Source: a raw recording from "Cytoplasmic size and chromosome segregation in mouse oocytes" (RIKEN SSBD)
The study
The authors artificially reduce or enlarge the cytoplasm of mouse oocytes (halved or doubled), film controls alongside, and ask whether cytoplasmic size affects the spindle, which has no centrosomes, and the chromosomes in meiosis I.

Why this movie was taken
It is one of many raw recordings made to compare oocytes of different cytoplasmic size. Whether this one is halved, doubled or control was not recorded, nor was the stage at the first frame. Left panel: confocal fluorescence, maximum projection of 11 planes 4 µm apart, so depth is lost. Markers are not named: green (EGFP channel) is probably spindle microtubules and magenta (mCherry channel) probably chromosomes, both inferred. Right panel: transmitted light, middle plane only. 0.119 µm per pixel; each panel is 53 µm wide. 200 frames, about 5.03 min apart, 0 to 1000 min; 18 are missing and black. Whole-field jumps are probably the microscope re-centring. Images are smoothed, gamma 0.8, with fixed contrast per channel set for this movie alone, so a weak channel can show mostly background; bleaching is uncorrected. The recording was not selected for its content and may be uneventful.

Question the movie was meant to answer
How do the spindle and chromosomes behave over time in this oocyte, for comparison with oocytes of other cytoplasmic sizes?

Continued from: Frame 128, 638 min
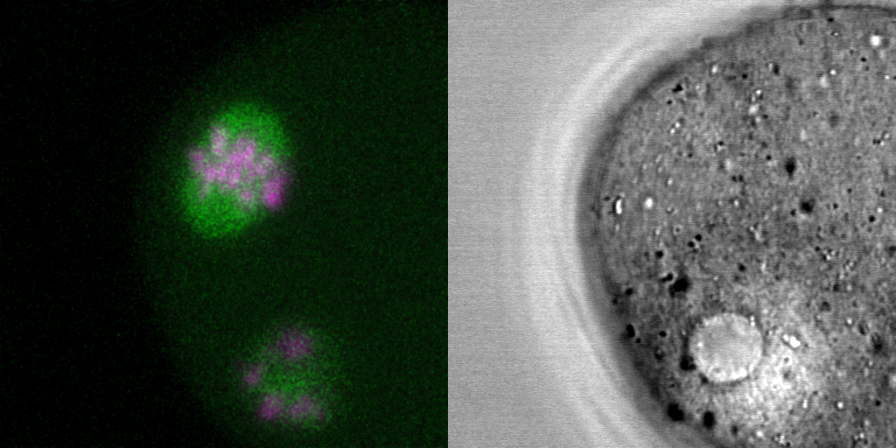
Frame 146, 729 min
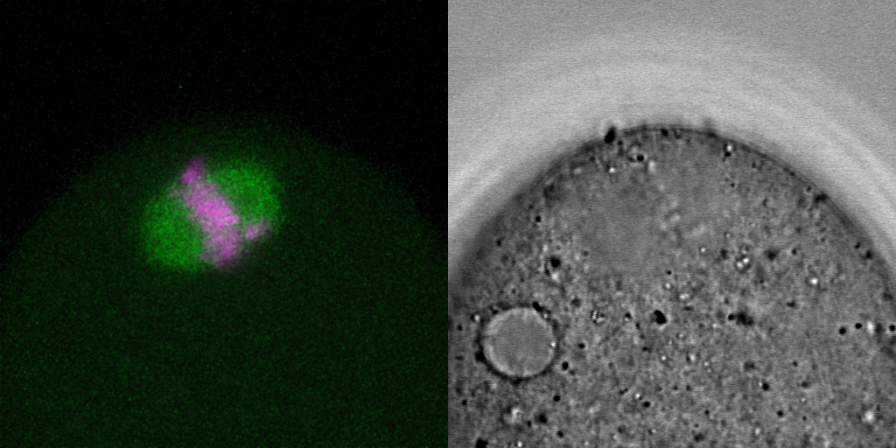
The oocyte completes its meiosis II spindle and holds a metaphase II-like state. By 653 min the chromosomes have gathered into a ragged plate with the probable microtubule marker filling both halves, and this two-sided form persists through several viewing angles, so bipolarity no longer rests on one projection. The spindle stays near 18 µm long with broad ends and a plate about 13 µm across, smaller than in meiosis I at 256 min. The plate still loosens briefly (683 and 719 min) and tightens; at 729 min one chromosome sits about 4 µm off it, so congression is incomplete or attachments are still being corrected, though tilt contributes.

The spindle centre stays about 10-11 µm beneath the cortex, axis roughly parallel to it. From 653 to 729 min, spindle axis and vacuole line turn about 70° in the same sense, but their separation varies from about 20 to 26 µm and the axis overshoots at 683 min, so whole-cell rotation is mixed with rolling. No sister separation appears; in other mouse eggs, Emi2 restrains APC until fertilization.

The polar body is out of view by 648 min, probably rolled or slid beyond the imaged volume.

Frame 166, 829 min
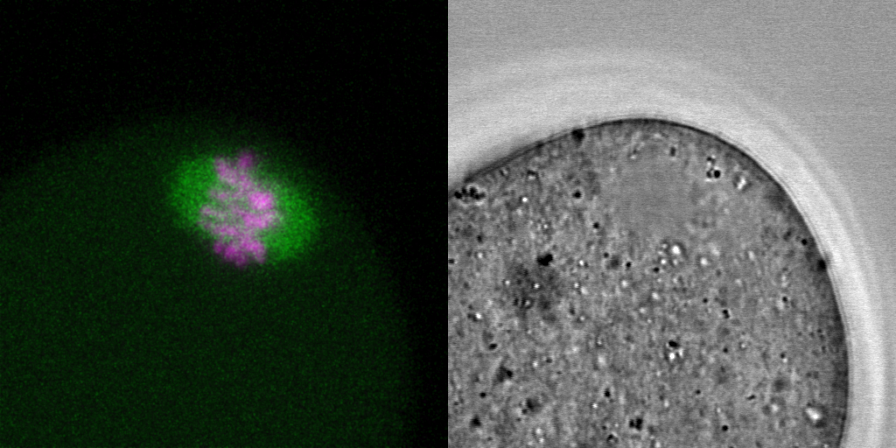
The oocyte stays in a metaphase II-like state, more than five hours after anaphase I, with no sister separation; this fits a cytostatic arrest, though Emi2 activity is not shown.

The plate alternates between a band with microtubules on both sides, as at 759 and 774 min, and a broader spread, as at 749 and 779 min. From 799 to 814 min the chromosomes fill a nearly round field about 11–13 µm wide, with at least a dozen rod-like bodies resolved, some pointing outward like a rosette. This is probably mostly the plate tilting toward the viewer: the probable vacuole loses focus as its projected distance from the spindle falls from about 23 to 15 µm, so the whole oocyte is rolling in depth. By 829 min microtubules again flank a central chromosome band, along an axis about 18 µm long. The band is deeper than at 729 min (about 9 versus 5 µm), from remaining tilt, real loosening, or both. No chromosome now sits clearly apart, so the earlier outlier may have congressed.

The spindle axis has turned about 50° but still lies roughly along the cortex, its centre about 9 µm beneath, so cortical anchoring probably persists.

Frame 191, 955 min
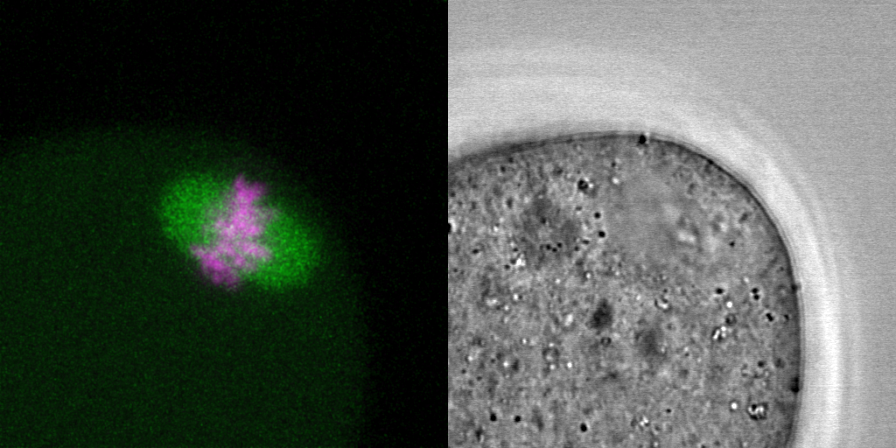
The oocyte still holds its metaphase II-like state about seven and a half hours after anaphase I, with no sister separation. This further supports a cytostatic arrest, probably Emi2 restraining the APC, though no activity is shown.

The arrested spindle is not static. Its plate tightens to about 6 µm deep by 869 min, loosens to about 9 µm at 894–915 min, then narrows again, with fuzzy, projecting chromosome edges. The tight state returns within 40 min of 829 min, so that deeper band was a reversible change rather than lasting loss of alignment. Tilt could produce it, as could microtubule turnover and unequal poleward pulls. Both halves stay filled, and the length settles near 20 µm instead of 18, a difference within what tilt could cause.

The axis swings too, turning nearly 50° between 889 and 899 min and then only partly back by 955 min, with the centre still about 10 µm beneath the cortex and the axis roughly along it. Granules rearrange around it meanwhile, so rolling, streaming or both occur while the spindle keeps its cortical place, probably through actin-based anchoring.

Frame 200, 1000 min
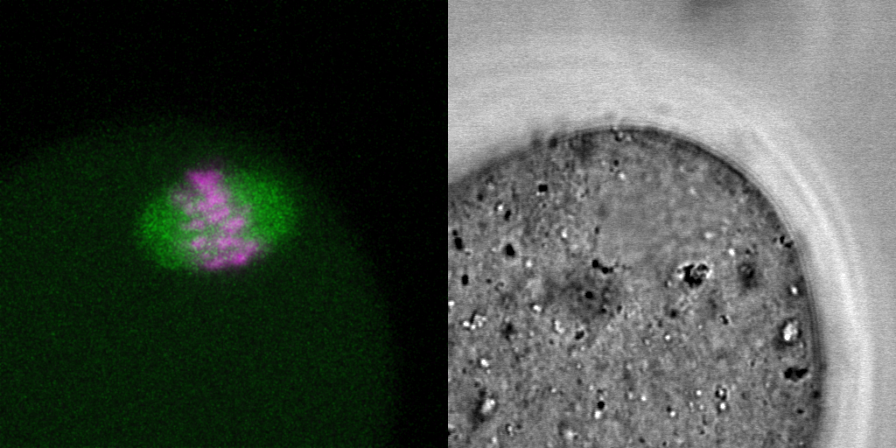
The oocyte ends the recording in its metaphase II-like state, about eight and a half hours after anaphase I, with sister separation still not evident. The plate briefly deepens from about 7 to 9-10 µm at 990-995 min, opening a microtubule-filled centre that could pass for early anaphase II. By 1000 min the chromosomes again form one ragged band, so tilt or reversible loosening is likelier.

The spindle keeps its general angle until 990 min, with a wobble at 980 min, then swings nearly 40° by 995 min. Large granules turn the same way, favouring whole-cell rotation. However, they had begun turning earlier, and one apparent granule's projected distance from the spindle falls from about 14 to 7 µm, so rolling or streaming also contributes. The spindle centre stays about 10 µm beneath the cortex, but its axis now looks oblique, one pole nearer the surface; anchoring probably persists, with parallel alignment less secure in this view.

This oocyte thus completed meiosis I and maintained a second spindle; its size group remains unproven.

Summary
The oocyte completed meiosis I and held a metaphase II-like spindle; marker identities are inferred. Its nucleus broke down at 5-10 min, probably through Cdk1 activity. Chromosomes then condensed while microtubules grew beside them from a lopsided patch into a ball, with bivalents spread around it by 90 min. The ball elongated from about 106 min, probably by motor-driven sorting, and the bivalents formed a ragged plate by 256 min. This state lasted, with loosening and realignment, until 492 min, while the spindle came from about 20 to 11 µm from the cortex after 382 min, partly through rolling. Homologs had separated by 497 min, lobes bulged from the cortex by 503 min, and by 513 min the spindle spanned a furrow, sending one set into the polar body. The central spindle narrowed to a thread at 573 min and broke at the neck by 578 min. Without visibly rebuilding a nucleus, the oocyte assembled new microtubules from about 588-593 min and a bipolar spindle with a plate by 653 min. This lay close beneath the cortex to 1000 min without evident sister separation, consistent with cytostatic arrest.

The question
The movie partly answers it. It clearly shows the sequence in this oocyte: lopsided assembly (0-50 min), ball (90 min), elongation (106-131 min), alignment (256 min), a flexing metaphase I plate on a spindle about 24 µm long (256-492 min), then anaphase about eight hours after nuclear breakdown (497-528 min). Several bodies trailed between the separating sets at 497 min but none remained visible from 503 min; the five-minute interval and projection could hide brief or subtle errors, and chromosomes were not counted. Comparison by cytoplasmic size is not possible: the roughly 60 µm diameter, against 70-80 µm for whole mouse oocytes (PMC4728387), favours a halved oocyte, but the treatment is unrecorded. Two other recordings of the set show oocytes of about 56 and 60 µm, with metaphase I spindles also near 24-25 µm long, but their treatment is unrecorded too.

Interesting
First, anaphase I began with the spindle centre about 11 µm from the cortex and its axis parallel to it; the spindle then bent and appeared to swing through the furrow. Most mouse oocytes in other work start with the spindle perpendicular (PMC6168559), so a small cell might need little migration or leave little room to turn; another oocyte of this set with a similar diameter also began anaphase along the cortex. Confidence is moderate because the cell rolls; tracking in three dimensions with actin perturbation would test this.

Second, the second spindle was shorter (18-20 versus about 24 µm). Its plate was narrower than the one at 256 min (about 13 versus 17 µm), but the first plate itself had narrowed before anaphase, so only the length difference is fairly secure. Fewer chromosomes or altered assembly factors could set its size; three-dimensional measurement after removing chromosomes or cytoplasm could separate these.

Third, the polar body assembled microtubules around its own chromatin from 593 min, while the oocyte built its second spindle. Both may have shared M-phase activity, perhaps inherited before separation. Microtubule growth is likely, true spindle formation uncertain here; in another oocyte of this set, the polar body held a two-sided microtubule array with a central chromosome band. A Cdk1 sensor, pole and kinetochore markers, and photobleaching across the neck would test this.

